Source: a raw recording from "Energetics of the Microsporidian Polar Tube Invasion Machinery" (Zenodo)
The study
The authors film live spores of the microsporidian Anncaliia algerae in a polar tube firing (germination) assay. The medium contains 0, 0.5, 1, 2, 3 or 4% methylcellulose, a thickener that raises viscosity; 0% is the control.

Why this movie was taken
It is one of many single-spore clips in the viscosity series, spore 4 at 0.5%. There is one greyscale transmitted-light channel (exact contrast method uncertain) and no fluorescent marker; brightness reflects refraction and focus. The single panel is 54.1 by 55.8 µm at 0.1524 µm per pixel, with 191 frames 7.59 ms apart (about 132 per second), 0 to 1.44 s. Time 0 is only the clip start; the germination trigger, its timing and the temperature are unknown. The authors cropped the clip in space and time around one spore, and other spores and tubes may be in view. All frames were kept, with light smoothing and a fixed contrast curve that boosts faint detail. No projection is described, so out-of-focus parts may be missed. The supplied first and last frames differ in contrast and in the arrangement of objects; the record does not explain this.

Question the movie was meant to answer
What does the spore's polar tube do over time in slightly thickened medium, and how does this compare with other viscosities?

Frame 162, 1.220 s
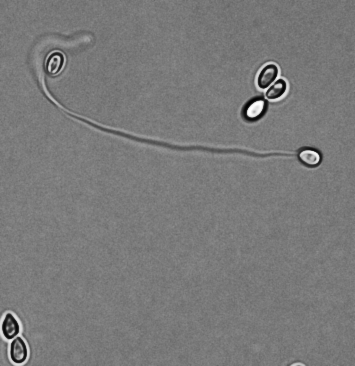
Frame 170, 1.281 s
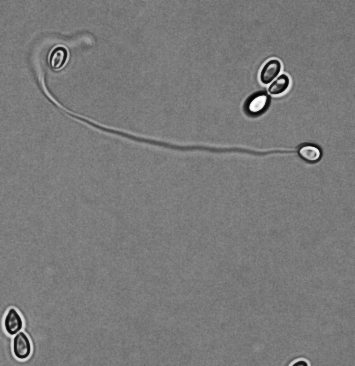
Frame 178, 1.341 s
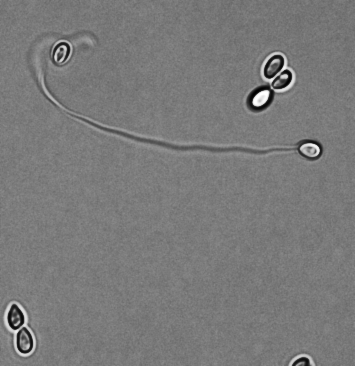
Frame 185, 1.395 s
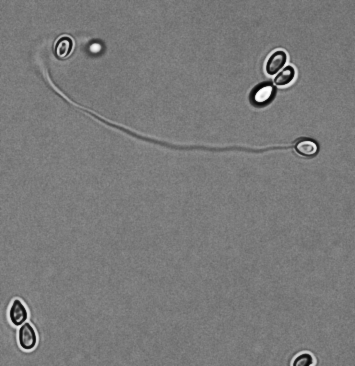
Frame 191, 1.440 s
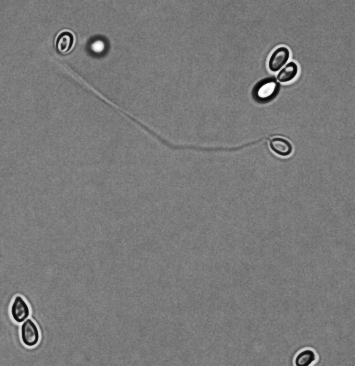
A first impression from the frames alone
Cargo exit is followed by a recoil that starts at the tip and reaches the spore later, as if the tube held tension until the tip opened. Seen: the body appears at the tip at 1.357 to 1.364 s and the distal shaft moves inward as it does. The spore starts moving along the tube axis about 15 ms later, peaks near 130 µm/s at 1.41 to 1.42 s, and ends about 4 µm along the tube, against the drift of its unfired neighbours. The traceable stretch between the mid-shaft bend and the spore shortens by about 3 µm. Established: at this scale motion is viscous and inertia-free, so a moving spore needs a force at that moment. Tube shortening after sporoplasm release has been reported (PMC10468886). Inference: the wall was held stretched by pressure or cargo, and opening of the tip let it relax. Stokes drag on a 4 to 5 µm body at 130 µm/s is about 5 pN in water and more in methylcellulose, which gives a rough floor for the pull. Before release, the along-axis lag behind the drift was only about 7 µm/s, so the pull rose more than tenfold. The order of events and the lag are the less described part.

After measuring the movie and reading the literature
Parasite spore jerks forward after its cargo leaves
In 2 of 2 free-floating spores that released cargo (probably from one recording), the emptied spore crept and then, about 50 milliseconds after the cargo appeared at the tube tip, was jerked about 5 micrometres along its tube; why it happens is untested.

Tests that could not be run come first. There is no depth record, so true length is unknown; no free-floating spore that failed to release; no tow outside 0.5% methylcellulose; and the two towed spores may share one recording (both files carry 61).

What is seen is clear. When the cargo body appears at the tube tip, the spent spore begins to move along its tube. In this movie the distal shaft moves at frame 180 and the spore at 181, while unfired neighbours drift on. The spore travels 4.4 um, peaking near 160 um/s. The stretch from bend to spore shortens from 18.4 to 15.7 um while still sharp, then to 14.0 um, and shaft marks move by graded amounts. Tilt may account for part of the last step.

The reported order does not hold up as a repeatable delay. It is one frame here and zero frames in the second floating spore, where an unfired neighbour also steps by 0.39 px against 0.99 px for the pair. Drag on the spore would also give a gradual start.

A longer delay does repeat, in 2 of 2 floating releases. The spore creeps, then jerks 46 and 53 ms after the body appears; the second pair moves 5.1 um and peaks near 175 um/s. Neighbours advance evenly through both jerks, so dropped frames, splicing or drift cannot have made them; this matters because the second file has irregular timestamps. Cropping cut both clips before the motion ended. There is no averaging, but the single focal plane can hide depth.

My explanation is a tube held extended by its contents that relaxes as they drain. Contrast falls shortly before both jerks and the body grows. The cause is untested. Contrast also changes with focus in a tube that released nothing, the dimming order differs between movies, and the 1% tube hardly dims. Two stationary spores shift only 0.15-0.17 um after release, and two without release show no late recoil.

Cargo-dependent shortening and recoil are already in print: PMC7526891 for this species and E. hellem, with segments contracting at different times, and PMC10931468 for V. necatrix, where tubes without sporoplasm release do not shorten. Myxozoan tubules pull their spore in slow and fast steps. What remains is the creep-then-jerk timing and spore tow in two A. algerae spores. Frixione 1992 was not available and may contain some of it.

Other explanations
(1) Tension held until the tip opens, relaxation front travelling tip to spore (first reader): about 12%. For: distal shaft first by 1 frame in the main movie. Against: 0 frames in spore 1; both jerks come 46-53 ms later; a front would need its transit measured at several points, which failed because late template tracking is unreliable. (2) Tilt or foreshortening: about 15%. For: spore focus and orientation change at 187-191, no depth record. Against: -15% at 188 by tilt alone needs about 32 degrees, about 10 um of depth, with the tube still sharp; and it repeats in spore 1. It probably adds to the last -24%. (3) Forward cargo flow had dragged or pushed the tube and its end lets bends relax: about 12%; not separable from the best explanation here, though it does not itself predict graded axial shortening. (4) Spore wall buckling or a jet: about 5%; not tested. (5) Drift, dropped frames or splicing: about 2%; unfired neighbours advance evenly through both jerks. Remainder: unknown.

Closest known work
Nearest: PMC7526891 (passages opened), same species. Same: tube shortens after cargo ejection; waviness falls as cargo emerges; in E. hellem shortening is distributed and the S6 video legend says segments contract at slightly different times. Differs: A. algerae 3% at 3 s; no spore tow or timing in the passages read. It cites Frixione 1992 for A. algerae shortening (not opened). PMC10931468 (opened): V. necatrix shortening after cargo, none when no sporoplasm is ejected, filled tubes wider than empty ones, mechanical recoil discussed. So cargo-dependent recoil is already in print. PMC10468886 (opened): review, rapid shortening once sporoplasm is released. PMC5064783 (opened): myxozoan tubules contract slowly then fast, and pull the spore if anchored. PMC10942582 (opened): source, not reported in passages read. Left as new: creep-then-jerk timing and spore tow in 2 A. algerae spores.

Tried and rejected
Rejected: reproducible tip-to-spore delay (1 frame, 0 frames). Not used: template tracking of moving shafts after about 183, which wanders; window shifts before 184, within about 1 px; 0.5% spore 6 tracking before frame 150, unreliable through focus change. Could not be run: viscosity scaling (both tows at 0.5%), true 3D length (no depth), a free-floating spore that does not release, independent recordings, tube diameter below the optical limit, and transit time at several arc lengths in three dimensions. The 0.5% spore 7 and 0% spore 9 movies were not opened (limit of 5). Two runs failed or stopped part-way; missing parts rerun in a check. Force: Stokes drag in water at 160 um/s on a 4-5 um body is about 6-7 pN (my calculation); viscosity here is not measured by me, so only a rough floor.

